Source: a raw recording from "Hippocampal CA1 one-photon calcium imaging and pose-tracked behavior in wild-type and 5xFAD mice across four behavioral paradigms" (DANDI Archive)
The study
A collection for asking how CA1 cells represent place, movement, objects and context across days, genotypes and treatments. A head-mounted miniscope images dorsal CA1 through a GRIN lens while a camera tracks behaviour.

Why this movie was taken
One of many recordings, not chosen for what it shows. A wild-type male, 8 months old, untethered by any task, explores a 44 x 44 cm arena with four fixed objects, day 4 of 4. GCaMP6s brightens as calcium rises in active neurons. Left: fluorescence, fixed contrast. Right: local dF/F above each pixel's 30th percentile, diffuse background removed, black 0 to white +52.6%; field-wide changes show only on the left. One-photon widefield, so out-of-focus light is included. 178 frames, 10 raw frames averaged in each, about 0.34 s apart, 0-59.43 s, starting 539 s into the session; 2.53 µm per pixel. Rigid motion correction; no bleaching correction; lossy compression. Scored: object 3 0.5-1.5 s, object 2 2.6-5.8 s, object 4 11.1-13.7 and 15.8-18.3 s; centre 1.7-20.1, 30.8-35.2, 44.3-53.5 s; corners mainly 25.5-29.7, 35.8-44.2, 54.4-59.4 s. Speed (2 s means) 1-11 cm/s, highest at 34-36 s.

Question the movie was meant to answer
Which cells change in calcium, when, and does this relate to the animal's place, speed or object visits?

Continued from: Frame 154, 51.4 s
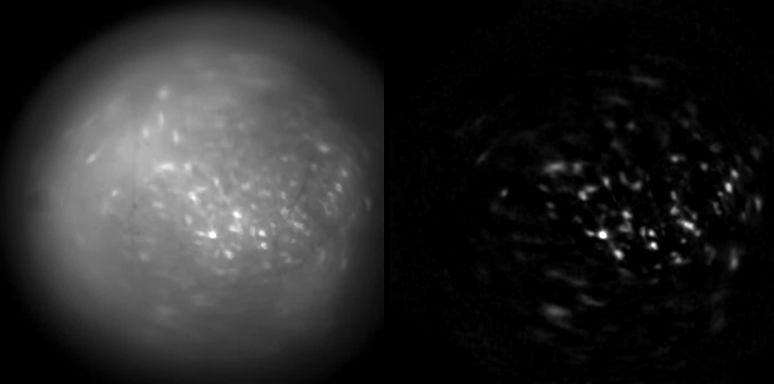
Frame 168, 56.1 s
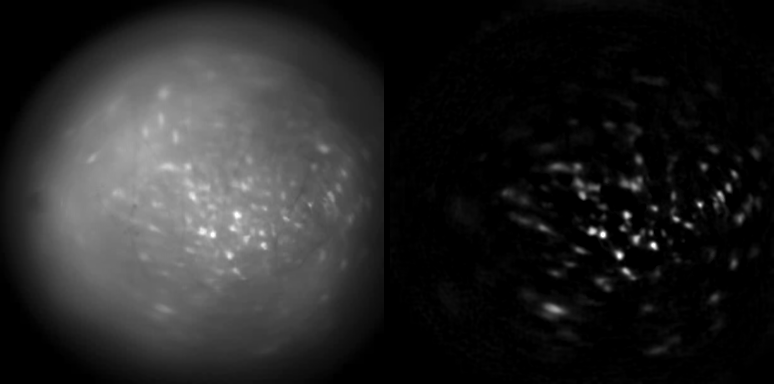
CA1 builds its centre ensemble in steps, then adds cells as the mouse leaves the centre at 53.5 s and enters the corners at 54.4 s. The soma that surged at 51.4 s holds its peak for more than four seconds, longer than decay alone would allow, so firing probably continues. Above it and toward the right margin, a soma strengthens by 52.0 s; the soma just below the surging one follows by 53.1 s. The running-period soma also brightens again by 52.4 s, back to its level after the fast run, although the mouse is now at only 3-8 cm/s. All remain active into the corners, so a centre-only account is too simple, although slow GCaMP6s decay blurs the offset.

Corner recruitment is also staggered. By 55.4 s a soma beside the surging one and an elongated cell below the trio brighten, and a compact cell toward the right margin strengthens through 56.1 s, while the bar-shaped cell dims. This fits overlapping place or movement fields better than a boundary response. By 56.1 s, lower-field and cluster-side elongated bodies brighten together; resting structures lose a little sharpness at the same time, so a small focus change may contribute there, less so to the earlier, isolated somatic rises.

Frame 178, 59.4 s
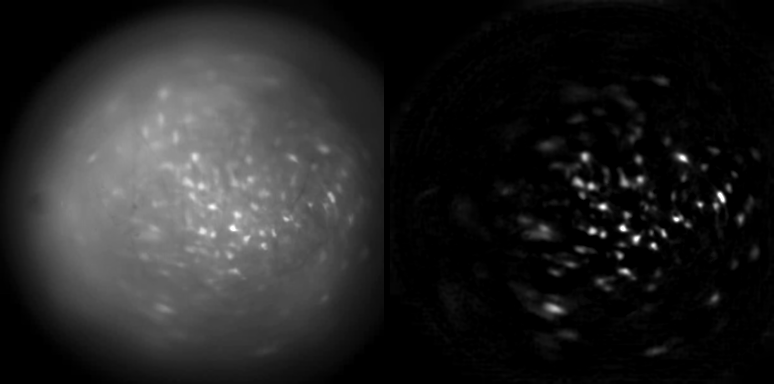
CA1 keeps replacing its corner ensemble to the end of the minute, with at least three recruitment steps during one stay. By 56.7 s a soma between the central group and the right margin brightens sharply, along with another farther toward the margin and a pair above the centre. Two cells on the cluster side are clear by 57.8 s. A central soma and an elongated right-margin cell then climb from 58.4 s, and a soma at the upper right goes from barely visible at 58.4 s to one of the brightest by 59.4 s. Several somata active at 56.1 s dim, including one just above the central group. These spread onsets argue against one corner signal; place fields, heading or movement remain likely drivers.

A thin forked process and compact body sharpen together by 57.8 s, so here no process-before-body order is resolved. Refocusing could contribute to broader shape changes. One pass through these places cannot establish tuning, but no object visit was needed for this recruitment.

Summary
CA1 pyramidal cells probably supply most of the somatic signal here: spiking admits calcium, GCaMP6s brightens, then fades, typically over 4-8 s. Through the minute the active set was replaced continually, about five onsets per second across some 140 tracked sites, with neighbours no more synchronous than chance. One central soma stayed level through visits to objects 3, 2 and the first to object 4, then dimmed from about 15 s, which fits prolonged firing better than fixed baseline. One compact soma rose on both object 4 visits (11.4-11.8 and 17.5 s), but also at 24.2-25.5 and 43-44 s away from any object. Others rose around corner stops (21.8-27.2 s) and at centre entry (30.9 s). One soma climbed from 33.6 s around the fastest run, dipped only slightly, brightened again at 52 s and was still raised at the end. New ensembles formed in the centre (50.7-51.4 s) and corners (55.4-59.4 s). Branched signals (3.4-16.5 and 36.9-43.0 s) developed more slowly, probably dendritic, neuropil or glial calcium. A diffuse signal at the cell-poor margin rose by two thirds at 7.1 s and drifted inward until about 15 s.

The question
The movie answers partly. It shows clearly that individual cells change, and when: compare 0.0, 12.1, 27.2, 37.9 and 59.4 s, where different somata dominate. It does not tie them to behaviour. Somatic onsets came equally often in the centre and corners (about 5 per second each) and did not rise with speed. Object contact is unnecessary for strong recruitment (22.8-27.2, 50.7-51.4 and 56.7-59.4 s), and the best object 4 candidate also fired elsewhere. Speed alone fits the running-period soma poorly, because it started before and long outlasted the fast run. Field-wide fluorescence followed speed loosely (r about 0.4), which neuropil or blood flow could give. On day 2 the same mouse, settled in a corner at 3 cm/s or less, recruited cells at nearly the same rate, so much of this turnover may be ongoing network activity rather than passage through places. Few repeat visits, no shown trajectory and slow indicator decay prevent tuning from being assigned.

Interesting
A diffuse patch travelled from the cell-poor margin inward at roughly 11 µm/s (0-15 s), and another drifted along the far lower margin (32-47 s). In the day 2 recording the first followed almost the same path while the mouse sat in a corner, so it does not need locomotion or objects. Slow confined waves of 5-25 µm/s are a known artefact of synapsin-driven AAV GCaMP in CA1 [PMC11265795]; that the same happens under CAG is a guess. Confidence in a slow travelling signal is moderate to high, in its cause low. Two-photon imaging, lower viral titre, a calcium-insensitive reference channel and field potentials would separate neuropil, glia and blood flow. The separate swelling in the cell-poor region (from about 27 and at 44.3 s) is as unexplained.

Process-like calcium sometimes appeared before a compact body brightened (3.4-8.7 and 36.9-38.9 s). This could be local dendritic calcium preceding somatic firing, internal release or glial signalling. Resting structures stayed equally sharp, so general refocusing is unlikely, but overlapping cells could mimic it, and at 57.8 s no order was resolved. Confidence is low. Two-photon volumetric imaging with sparse, cell-type-specific GCaMP would test it.

Two somata stayed bright far longer than indicator decay allows (0 to about 18 s; 33.6 s to the end). They may be persistently firing or broadly tuned pyramidal cells, or interneurons. Confidence in prolonged calcium is good, in cell type low. Whole-session traces, electrophysiology and interneuron labelling would help.

